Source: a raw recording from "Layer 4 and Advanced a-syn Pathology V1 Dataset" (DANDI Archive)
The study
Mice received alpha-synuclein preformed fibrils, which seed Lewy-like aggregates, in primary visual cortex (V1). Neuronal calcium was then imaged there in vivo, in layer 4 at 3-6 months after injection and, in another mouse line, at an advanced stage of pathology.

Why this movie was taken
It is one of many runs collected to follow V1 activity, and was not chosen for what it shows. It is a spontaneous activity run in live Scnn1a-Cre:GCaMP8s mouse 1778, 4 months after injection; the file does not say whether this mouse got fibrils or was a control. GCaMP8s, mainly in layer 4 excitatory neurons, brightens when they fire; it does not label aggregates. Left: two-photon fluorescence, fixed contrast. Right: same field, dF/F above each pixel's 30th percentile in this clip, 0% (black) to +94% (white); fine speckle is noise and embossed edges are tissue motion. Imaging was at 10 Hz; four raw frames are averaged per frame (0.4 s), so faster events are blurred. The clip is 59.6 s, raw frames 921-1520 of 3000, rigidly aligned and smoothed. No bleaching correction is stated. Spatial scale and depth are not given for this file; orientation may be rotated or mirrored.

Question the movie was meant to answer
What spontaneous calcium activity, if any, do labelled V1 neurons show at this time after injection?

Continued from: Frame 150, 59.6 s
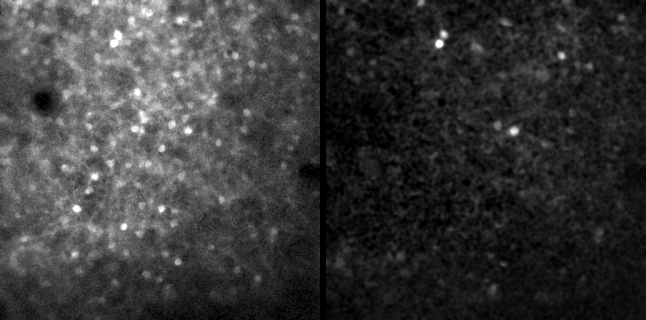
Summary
Mainly layer 4 excitatory neurons integrate thalamic and local input, with inhibition limiting how many fire. Spikes admit calcium, GCaMP8s brightens, and pumps and exchangers then return the cell to baseline. Over the minute, activity stayed sparse and kept changing hands. One central (mid-field) soma led at 0.0 s, sagged by 3.2 s, burst again at 4.8 s and ran from about 8 to 24 s, probably through repeated spiking, while scattered neurons joined and left. Between about 22 and 26 s the early active set gave way to a different one. After a lull at 28.8 s, an upper-right soma ran from about 30 to 35 s, and an upper-left one from 33.2 to 48 s. Further troughs came at 36.4–37.6, 54.4–56.0 (the deepest, at 54.8–55.2 s) and 58.0 s. The upper-central pair led from 45.6 s and was bright again at 59.6 s beside a right-of-centre cell that had also fired near 44 s. The diffuse signal rose and fell repeatedly. The resting-cell pattern survived these swings, unlike the jolt at 33.2 s, so neurites or out-of-focus cells are likelier sources than focus changes; illumination changes are not excluded.

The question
The movie answers it largely. Labelled neurons clearly show spontaneous calcium activity: sparse, asynchronous for the most part, with short transients, several long runs and repeated lulls. Different active sets at 0.0, 19.2, 41.6, 52.8 and 59.6 s show the turnover, and several cells recur: the lower-right soma at 24–28, 31–32 and 51–53 s, for example. The number of active somata tended to follow the diffuse signal, and about nine or ten somata rose together at 50.8, 53.6 and 56.8 s, at or slightly above the most expected from independent timing; background changes could inflate these counts. Network-wide synchrony is not established. Spike counts, events faster than 0.4 s and peaks at the display ceiling cannot be read. "Spontaneous" here includes unmeasured behaviour. With treatment unknown and no comparison, the movie says nothing about whether alpha-synuclein changed this activity.

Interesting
First, the turnover at 22–26 s was nearly complete. Of 47 somata that rose more than 50 percentage points above their surroundings, 22 did so only before 22.4 s and 25 only after 26 s; random timing would leave about nine in both. A change of behavioural state, drive or inhibition could cause this, but the resting pattern also shifted slightly then, so a small tissue displacement may contribute. Several old and new cells remain visible at rest on both sides. The switch is clear, its cause is not; pupil and running records with volumetric imaging would decide.

Second, the touching upper-central cells fire partly independently. Both were high together from about 49 to 54 s, the upper was stronger in the fade at 54–56 s, and the lower took over at 57.2 s. They do not strictly alternate. Shared input with separate thresholds, or indirect inhibition, could explain this; longer recordings, neuropil-corrected correlations and targeted optogenetic stimulation would test it.

Third, a few neurons stay raised for many seconds while neighbours turn over. Sustained drive, high intrinsic excitability or slow calcium clearance could explain this. The persistence is clear, but repeated spiking is only probable; simultaneous cell-attached recording would decide, and repeated sessions would show whether these cells are consistently active.

